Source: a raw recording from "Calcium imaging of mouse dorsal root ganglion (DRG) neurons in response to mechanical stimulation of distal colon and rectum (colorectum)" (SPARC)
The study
The authors keep DRGs connected to the colorectum ex vivo and image sensory neurons while applying mechanical stimuli (distension, mucosal shear) and chemical stimuli to the gut, to characterize colorectal afferents and locate them across thoracolumbar and lumbosacral ganglia.

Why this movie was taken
It is one of many recordings, not selected for its content, and may be uneventful. It shows the T13 ganglion of a 16-week female mouse, zymosan group. The stimulus, read from the file name, is fluid flow along the colorectal lining (mucosal shear); onset times are not recorded. VGLUT2 sensory neurons express GCaMP6f (brighter when calcium rises); only a small share of a ganglion's neurons serve the colon. Top: widefield fluorescence, reduced in size. Bottom: same field, aligned, each spot's rise over baseline relative to its surroundings (black none, white 4%), lightly smoothed in space and time. It hides field-wide changes; focus shifts, movement or debris can light it up, and rings or crescents during shifts are probably dust. 175 frames, 0 to 34.8 s, one in 12 of 2100 kept, so brief events can be missed. Scale unknown; the record's pixel size and frame rate do not fit this file.

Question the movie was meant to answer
Do any neurons in this ganglion change calcium during mucosal shear of the colorectum, and if so where and when?

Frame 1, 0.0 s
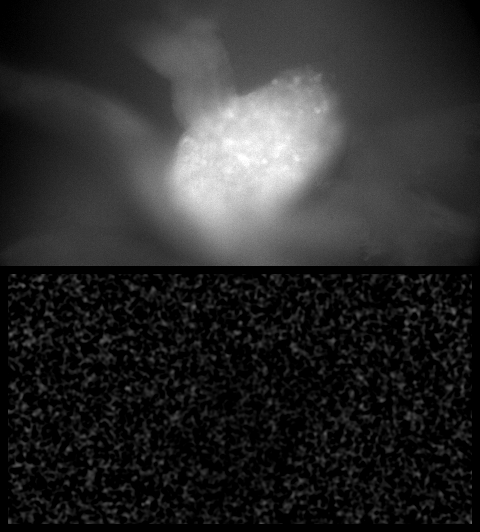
The T13 ganglion is a packed cluster of sensory neuron cell bodies, and the dimmer cords joining it are probably its spinal nerve and root. Each neuron sends one branch to the periphery and another to the spinal cord, and a few of those here should reach the colorectum. When flow drags on the lining, mechanically gated channels in mucosal endings can depolarize them. If spikes follow and invade the cell body, voltage-gated calcium channels open and GCaMP6f brightens, typically rising within a fraction of a second and fading over about a second or more after firing stops. The experiment asks which cells do this under shear. In other mouse work, intracolonic zymosan sensitizes colorectal afferents, so this animal's endings might respond more readily, though one recording cannot test that.

At present the ganglion looks quiet. VGLUT2 neurons glow across its body, with individual rounded somata resolved best near its upper edge and overlapping haze elsewhere. This brightness mostly reflects indicator expression, resting calcium and the number of stacked cells, so a bright soma is not necessarily a firing one. The rise-over-baseline map shows only fine grain, no stronger over the ganglion than outside it, and no soma-sized signal stands out. Steady firing already included in the baseline would not show.

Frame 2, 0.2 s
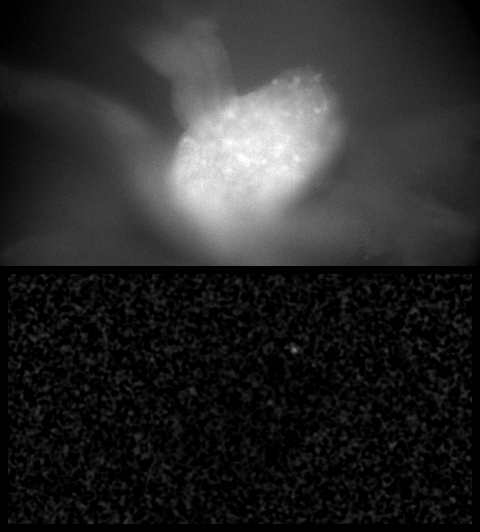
One neuron near the ganglion's upper edge probably has raised calcium. A compact, roughly soma-sized spot stands well above the grain there, at about 1% over baseline. If it is real, the likely cause is one or a few spikes invading that cell body and opening voltage-gated calcium channels. Whether the rise began just now is uncertain: the opening frame is much noisier, so the same signal could already have been present at 0.0 s. The neighbouring somata do not brighten with it, as expected if a single afferent fired.

The evidence is still thin. The spot lies among sharply outlined somata, where a small movement could mimic calcium, although the ganglion hardly moves between these two frames. Persistence over the next frames followed by a smooth decay would favour calcium. Even then, without a known flow onset, spontaneous firing could not be told from a shear response. The rest of the ganglion remains quiet.

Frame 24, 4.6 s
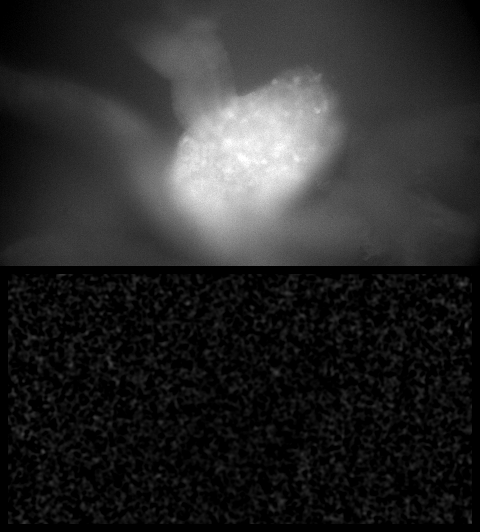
The neuron near the ganglion's upper edge probably had a brief calcium transient that has now ended. Its signal holds until about 1.4 s, is dimmer at 1.6 s and is lost in the grain by about 2.2 s. That persistence and fade suits GCaMP6f after one or a few spikes, as calcium is pumped out or taken up by stores. A second rise at the same spot from 3.6 to 4.2 s, gone by 4.6 s, suggests the cell fired again with fewer spikes. The ganglion stays almost still through both events and twitches only afterwards, at 4.4 s, so tissue movement explains them poorly.

A second neuron, deeper in the upper ganglion, is also becoming active. Its soma-sized spot leaves the grain at about 2.4 s and holds weakly, near 0.5% over baseline, from 3.4 to 4.6 s. A slow rise to a steady level suits low-rate firing that keeps replacing calcium as it is cleared, although a slow local focus change could look similar. Sparse activity like this could be spontaneous; without a flow onset, shear cannot be credited, and no widespread recruitment is visible.

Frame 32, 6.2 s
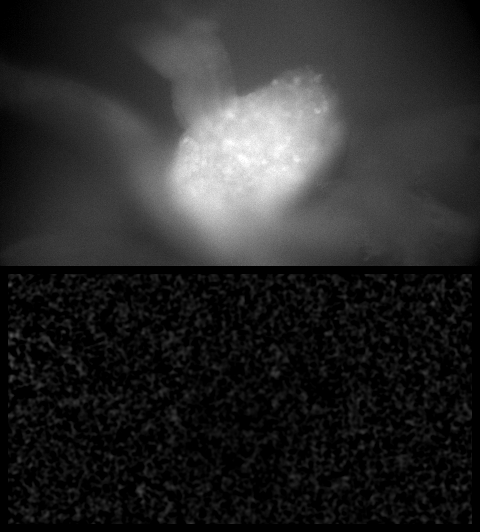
The whole preparation moves during this interval, and the flow may be starting. Between about 5.0 and 6.0 s the ganglion shifts by roughly a twentieth of a soma's width and begins to rock, and the dim cord moves more than the ganglion. The gut is still attached through its nerves, so liquid entering the colorectum could tug on the ganglion. In another shear recording of this ganglion, three neurons light up within about 1.5 s of a similar shift near 5.2 s, which makes flow onset a reasonable guess here, but no stimulus mark confirms it.

The neurons do not answer the shift with a clear calcium rise. The deeper upper-ganglion cell keeps its weak signal, which started before the movement, so that activity cannot be credited to flow. The upper-edge cell stays silent. If shear is now dragging on the mucosa, it is not yet driving these afferents hard enough to stack GCaMP6f transients into a strong, lasting rise. The streaks near the dim cord by 6.2 s fit its movement better than calcium in its axons. Single spikes in deep or blurred somata could still go undetected.

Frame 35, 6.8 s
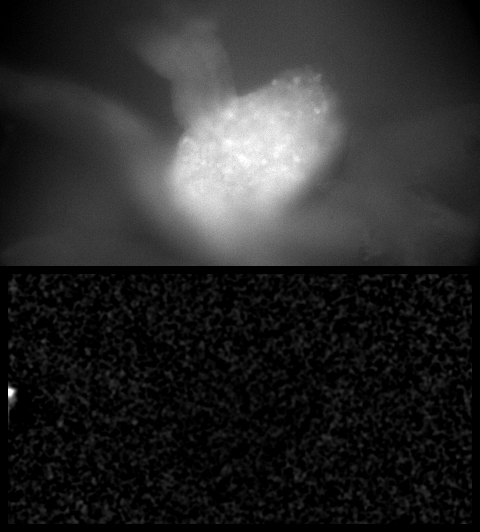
The ganglion's neurons show no new calcium rise through 6.8 s, and the upper-edge cell stays silent. The weakly active cell deeper in the upper ganglion is still detectable at 6.4 s but sinks close to the grain by 6.8 s, so its firing may have slowed. If shear is under way, it is not recruiting neurons here at a level this map can detect.

The one strong signal is probably not neuronal. It appears at 6.4 s at the very margin of the field, saturates the map by 6.6 s and persists at 6.8 s, but it lies in dim background beside the cord, far from any cell body. Calcium in a passing axon would be expected to follow the cord. The preparation is rocking, and the cord swings by more than the ganglion does, so debris or tissue carried across the border is likelier; a small added glow becomes a large percentage where the background is nearly dark. The streaks near the cord strengthened at 6.4 s and then faded, which fits the same movement.

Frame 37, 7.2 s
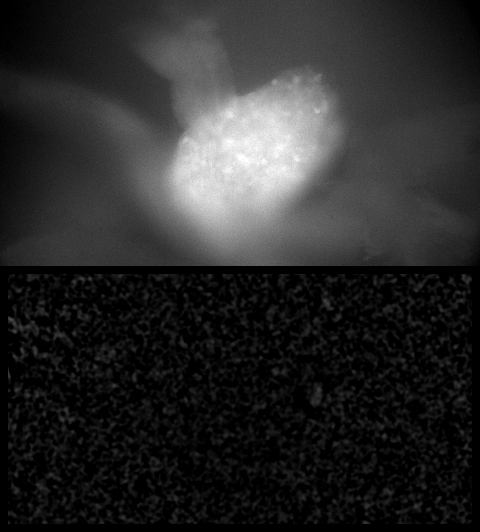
The ganglion's neurons still show no convincing calcium response, so any shear at this moment is not visibly recruiting T13 afferents. One patch about the size of a soma rises faintly above the grain at 7.2 s, on the ganglion's flank just below the sharp-edged upper somata. A neuron there could be starting to load calcium after a spike or two, but movement is the likelier cause: the ganglion swings back by a small fraction of a soma's width in the same frame and blurs slightly, and the patch is paired with a loss of signal on its inner side. A shifted edge gives gain and loss together, whereas calcium in one soma should give only a gain.

The signal at the field's margin collapses by 7.0 s and is gone at 7.2 s. Losing such a strong signal this quickly, away from any cell body, suits debris or tissue carried out of view better than calcium being cleared from a neuron.

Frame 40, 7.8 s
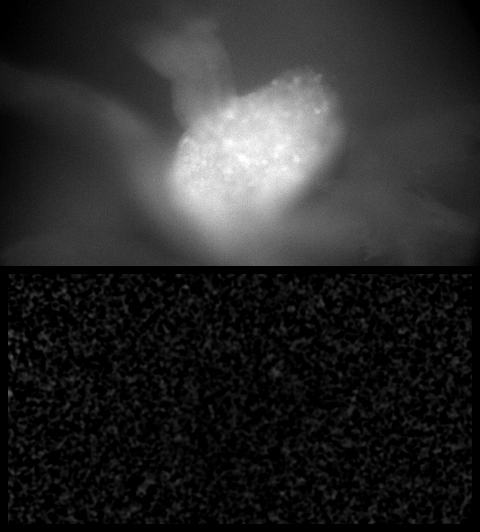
The flank patch flagged at 7.2 s does not become a convincing responder. It holds, perhaps slightly stronger, at 7.4 s, is barely detectable at 7.6 s and is lost in the grain by 7.8 s. One spike could give a small GCaMP6f transient this short, but the patch disappears just as the ganglion swings back and sharpens again. A brief tissue shift that moved the flank's bright edge and then reversed therefore fits better than calcium.

The deeper neuron in the upper ganglion behaves differently. Its weak signal strengthens through 7.4 to 7.8 s, to about 0.6% over baseline, in the same place as before. It does not reverse with the swing, so renewed low-rate firing is plausible, though still faint. Weak flecks returning at the field's margin by 7.8 s lie away from any cell body. If shear is under way, it is still not driving strong firing that can be detected in these T13 somata.

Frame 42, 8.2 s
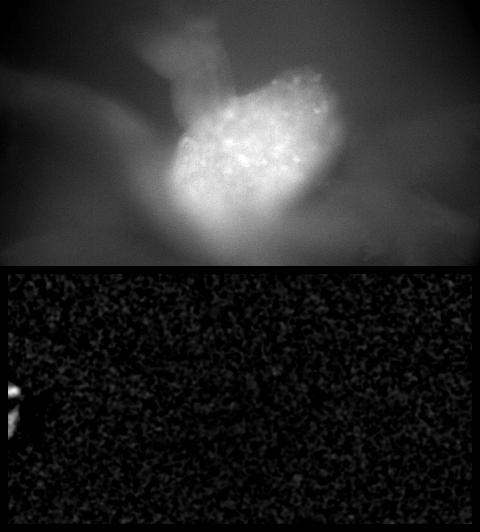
The T13 neurons show little change through 8.2 s. The cell in the upper ganglion keeps its faint signal, easing slightly but still above the grain at 8.2 s, which suits continued low-rate firing; it is too weak to credit to any stimulus. Nothing is renewed in the upper-edge or flank cells, and any shear now under way is not visibly recruiting others.

The preparation is still rocking. Strong signal returns at the field's margin at 8.0 s and grows into two patches by 8.2 s, in dim background beside the cord and away from any cell body, about 1.5 s after the first appearance there. The ganglion's small swings keep much the same pace. Repeated movement that carries debris or tissue in and out of view is therefore likelier than the single passage I favoured at 7.2 s. Flow, perfusion or gut contraction might be tugging on the attached nerve, but that is a guess, and movement at the ganglion would not show that sensory endings are firing.

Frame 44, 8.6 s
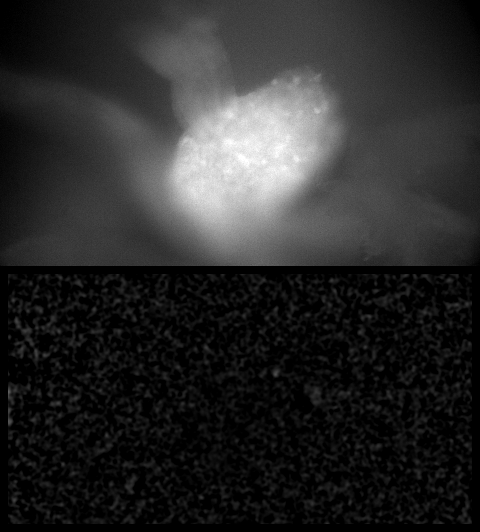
The upper-ganglion neuron dips at 8.4 s and brightens again at 8.6 s, at the place where its faint signal has hovered since about 2.4 s. A spike or two on top of low-rate firing could do this, but it has not yet shown the lasting rise and slow decay that would settle it.

The flank patch just below the sharp-edged upper somata also returns at 8.6 s, and movement is the likelier cause there. As at 7.2 s, it appears as the ganglion swings to the same extreme and the non-neuronal signal at the field's margin fades, and it again carries a matching loss on its inner side. The two appearances are about 1.4 s apart, the pace at which the whole preparation is rocking. The upper-ganglion spot shows no such paired loss and did not brighten at the previous swing. Perfusion, flow or gut contraction could be driving the sway. No recruitment by shear is visible.

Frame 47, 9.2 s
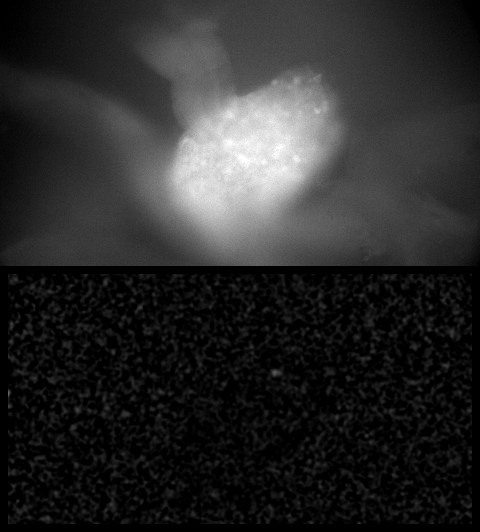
The neuron in the upper ganglion is now the better candidate for a calcium transient. Its soma-sized spot, faint at 8.6 s, strengthens by 8.8 s, holds at 9.0 s and is still clear at 9.2 s, at about 1% over baseline. Spikes invading that cell body and opening calcium channels would give this quick rise and lingering signal. The true change in the cell is probably larger, since out-of-focus glow from stacked neurons dilutes it in widefield.

The flank patch behaves differently: it lasts through 8.8 s and is gone by 9.0 s, when the ganglion swings back, while the upper cell stays bright through the same swing. Movement therefore explains the flank patch but not the upper cell. A local focus effect is still possible, and a gradual decay would strengthen the case for calcium. Because this cell was weakly active before the preparation began to rock, it could be a spontaneously firing neuron or one whose firing is being raised by shear. No other neuron joins in.

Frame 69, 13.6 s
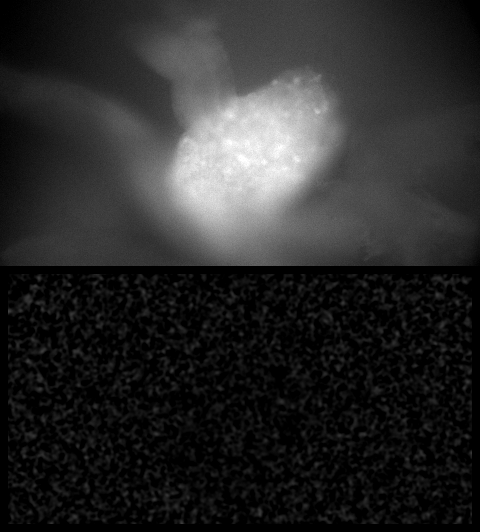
The upper-ganglion neuron probably did have a calcium transient, and it has now ended. Its soma-sized spot stays clear at 10.0 s, peaks near 10.4 s, dims by 11.4 s and reaches the grain by about 12.6 s. That is the gradual decay asked for at 9.2 s. In colorectal DRG work GCaMP6f separates single spikes at up to about 4 Hz, and faster firing merges into a raised level (PMC6513768). Roughly two seconds of held signal therefore suggests a train of spikes that kept reloading the cell body. Once firing slowed or stopped, pumps and stores would have cleared the calcium, and its weak earlier signal is gone too.

Movement explains this poorly, because the rocking dies away over these seconds without the cell following each swing. The upper-edge site also flickers at about 10.4 s, but it lies among sharp-edged somata and coincides with a swing, so it is a doubtful event. With flow onset unmarked, the burst could be a shear response or spontaneous. The ganglion is quiet at 13.6 s.

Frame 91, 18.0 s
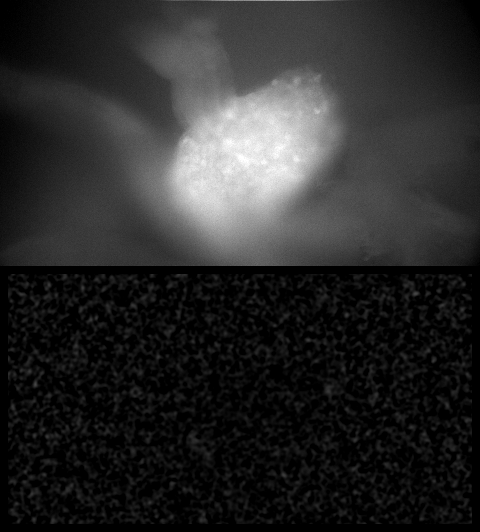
A neuron in the lower ganglion probably begins to raise its calcium late in this interval. Its soma-sized spot leaves the grain at about 16.4 s and holds near 0.5% over baseline through 17.6 s, easing slightly by 18.0 s. Low-rate firing would give such a weak, held signal. The ganglion is drifting only slowly now, so a sudden shift does not explain the onset, although slow focus drift could. Until then the T13 neurons are quiet, and the upper-ganglion neuron does not fire again.

On the flank, a soma-sized spot builds from about 16.8 s, peaks near 1% at 17.6-17.8 s and is already fading at 18.0 s. It lies about a soma's width from the earlier flank patch and comes without a tissue swing, so a brief transient is plausible, but its place at the ganglion's edge keeps it doubtful. A broad, diffuse patch near the opposite edge appears from about 17 s and holds weakly; its spread suits movement or out-of-focus light better than one cell. If shear is being applied, it is recruiting few cells, weakly and late.

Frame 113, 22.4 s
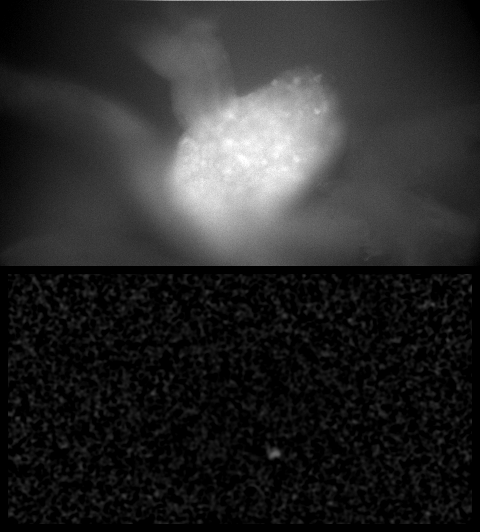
The lower-ganglion neuron is probably stepping up its firing. Its soma-sized spot, weak since about 16.4 s, strengthens to 0.7% over baseline near 19.2 s, eases without fully clearing by 21.0 s, then climbs steadily from 21.4 s and is clearly stronger at 22.4 s. Two bouts of spikes, the second stronger, on top of low-rate firing would reload that cell body in this way. The tissue there is smooth and blurred, so slight movement should change it less than the sharp-edged somata, although the ganglion is drifting slowly and only a later decay would settle it.

The burst neuron of 8.6-12 s fires again: at the same place in the upper ganglion, signal appears at 18.6 s, peaks near 20.2 s and is gone by 21.0 s, which suits a short burst. The two cells peak at different times, so a common shift explains them poorly. The flank patch is gone by 18.6 s, while the diffuse patch near the opposite edge lingers faintly to about 20.4 s without becoming a distinct soma. Activity is sparse, and without a marked flow onset it cannot be attributed to shear.

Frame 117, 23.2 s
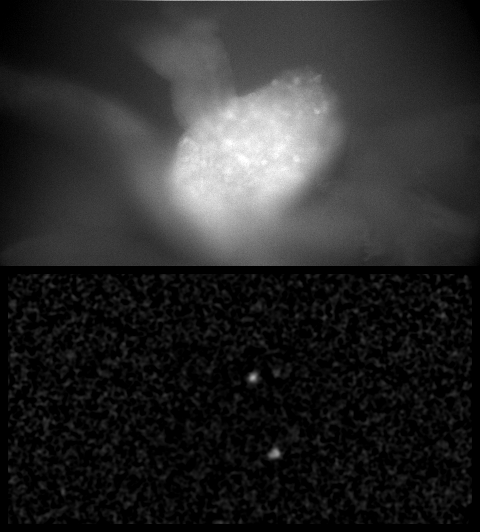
A new neuron has probably begun firing while the lower-ganglion cell stays active. A soma-sized spot in the upper ganglion is absent at 22.6 s, faint at 22.8 s, strong by 23.0 s and holding at 23.2 s, roughly 2-3% over baseline. So quick a rise in one cell body suits a brief volley of spikes opening its calcium channels. This is not the earlier burst cell: it lies more than two soma widths away. The burst cell itself is the fainter patch beside it, which leaves the grain at about 22.8 s, so it may be starting a third bout.

The lower neuron strengthens steadily over these 0.8 s, so further spikes are probably adding calcium faster than it is cleared. The sharp-edged somata, where movement should show most, do not light up, although a slight local focus change remains possible. Overlapping activity with staggered onsets could mean shear is reaching several afferents with different thresholds or latencies, or coincident spontaneous firing; without a marked flow onset, neither can be chosen.

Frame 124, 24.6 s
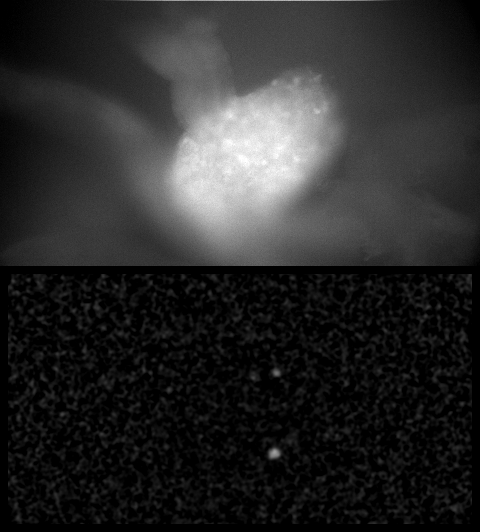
Three neurons now appear active, each on its own schedule. The newly recruited upper cell peaks at 23.2-23.4 s, falls from 23.6 s, pauses in its fall or rises slightly again near 24.2 s, and is barely above the grain by 24.6 s. A fast rise followed by about a second of decay is what GCaMP6f should show after a brief volley, perhaps with another spike or two on the way down. The patch beside it, which coincides with the burst neuron of 8.6-12 s and 18.6-21 s, brightens by 24.0 s and keeps strengthening, so that cell has probably entered another bout.

The lower-ganglion neuron keeps its signal, slightly stronger, for the whole interval. It has climbed and held for over three seconds, so it is probably still spiking. One cell falling while its neighbour rises and a third holds argues against a common shift, though a small local focus change could mimic the weaker signal. This is the busiest stretch so far and would fit shear recruiting a few afferents, but without a marked flow onset clustered spontaneous firing remains possible.

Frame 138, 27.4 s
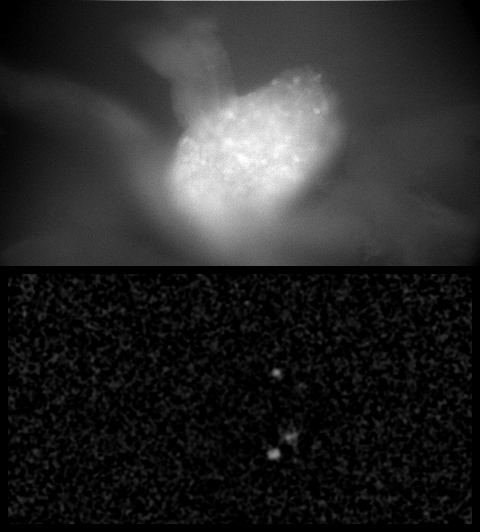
Two neurons are in sustained activity and a third site has joined them. The lower-ganglion cell has held its signal for nearly six seconds, easing a little after 26.2 s, and the upper burst neuron has climbed since 24.0 s and stays up through 27.4 s. One volley's GCaMP6f signal would have faded well before this, so continuing spikes are probably reloading both somata. The briefly active upper cell, by contrast, is lost in the grain by about 25.2 s.

Beside the lower neuron, a patch that only hints above the grain early on rises from 26.2 s over about a second and then levels. Its diffuse outline, broader than the other spots, suggests a deeper, blurred soma or more than one cell.

At 27.2-27.4 s the whole ganglion jumps back, against its slow earlier drift, by about a twentieth of a soma's width. None of the three signals jumps with it, which weakens movement as their cause. The other shear recording of this ganglion shows a similar reversal at the same time, so flow may be stopping, though no stimulus mark confirms it. Sustained firing with staggered recruitment would suit slowly adapting afferents under shear, but ongoing spontaneous discharge remains possible.

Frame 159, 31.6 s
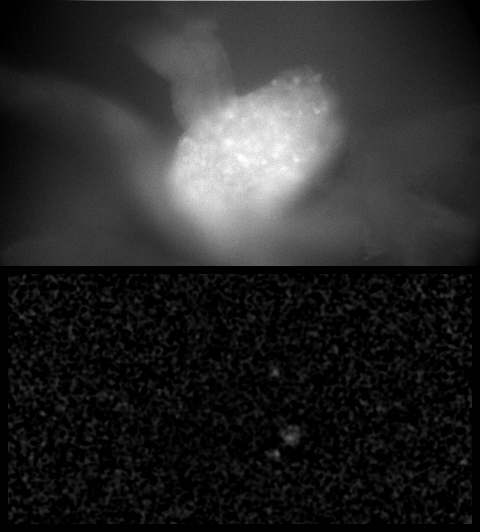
The sustained activity is winding down in two neurons while the third site keeps its signal. The upper burst neuron is bright through 28.8 s, dims by 29.6 s and then holds at about half its level from 30.0 to 31.6 s. The lower-ganglion cell declines gently to about 30.2 s, falls faster to about 31.2 s and then settles near 40% of its peak. Each falls over seconds and pauses partway, which suits spiking that slows rather than stops, while pumps and stores bring calcium down to a lower level.

The late-starting patch beside the lower neuron stays raised and rounded through 31.6 s, so its cell or cells probably still fire. Its persistence while its close neighbour fades argues against a shared focus shift.

Most of this decline follows the ganglion's jump at 27.3 s by one to several seconds. If that jump marked the end of flow, the two fading cells may be losing their drive and the third may be outlasting it; adaptation to continued shear or spontaneous bouts ending would look the same without stimulus marks. No new neuron joins.

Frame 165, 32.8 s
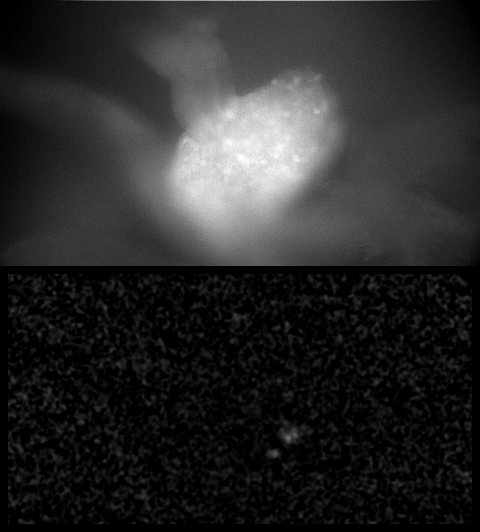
The T13 ganglion is down to two active sites, both in its lower part. The late-starting cell or cells keep a raised calcium signal throughout and look slightly brighter by 32.8 s. After more than six seconds, calcium entry from continuing spikes is probably still matching or slightly exceeding clearance.

The lower-ganglion neuron beside it does not finish fading: it stays weak but distinct, near 40% of its peak, and is a little clearer by 32.6-32.8 s. Slower firing may be holding its calcium at this lower level. The upper burst neuron does complete its decay, lost in the grain by about 32.4 s.

With the sharp-edged somata flat and the ganglion nearly still, a general shift explains this poorly, but slow local focus drift could still sustain two adjacent plateaus. Persistent firing would suit slowly adapting afferents under continued shear, afterdischarge once flow has ended, or ongoing spontaneous discharge; these frames cannot separate them. No new neuron joins convincingly.

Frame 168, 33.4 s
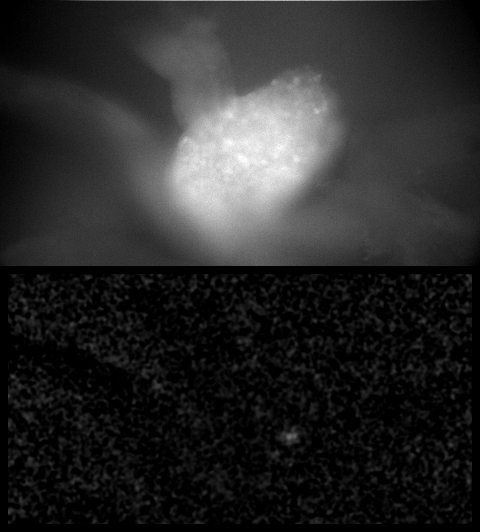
The late-starting cell or cells in the lower ganglion are now the only strong active site. Their calcium signal stays as high at 33.4 s as at 32.8 s, so continuing spikes probably still balance clearance. The small lower-ganglion neuron beside them fades from 33.0 s and is only weakly above the grain at 33.4 s, which would fit its firing slowing or stopping and calcium being cleared.

The timing calls for caution, because the light reaching the camera changes. At 33.0 s the whole field dims together, by about 4-5% in the cord and surrounding medium and under 2% in the ganglion, while the tissue hardly moves sideways. The map compares each spot with its surroundings, so the cord, losing most, stands out as a dark band with an apparent gain beside it. A fall that spans medium, cord and ganglion alike cannot be axonal calcium; a drop in illumination or stray light, or a focus change, is likelier. It may have hastened the small spot's loss. No new neuron joins, and shear still cannot be credited.

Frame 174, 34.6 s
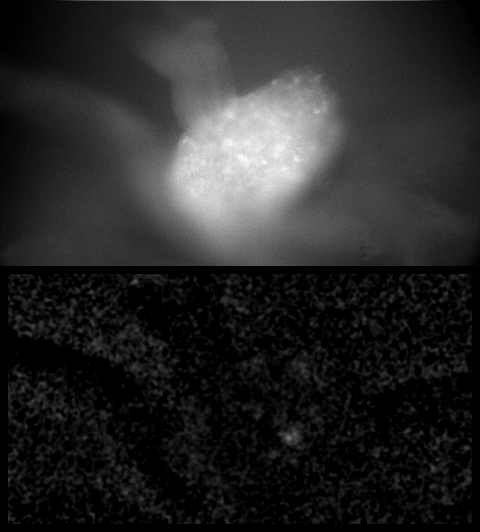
The late-starting cell or cells in the lower ganglion still hold their calcium signal through 34.6 s, about eight seconds after becoming distinct, so continuing spikes are probably still balancing calcium clearance. The small neuron beside them stays close to the grain.

Near the upper edge, a faint spot appears at 33.6 s, holds at 33.8 s and is gone by about 34.2 s. It coincides with the cell that signalled at the start of the recording, and one spike could do this, but it barely exceeds the grain and lies among sharp-edged somata.

The field-wide dimming deepens from 34.2 s, reaching about 7-9% in the cord and medium but only 3% in the ganglion, again with very little sideways shift. The spreading dark band, the gains beside it and the haze over the upper somata come from this uneven loss of light, not from axonal calcium. The lower plateau survives in the raw fluorescence relative to its immediate surroundings, so the dimming does not create it, but slow focus drift could still contribute, and with flow unmarked, shear cannot be credited.

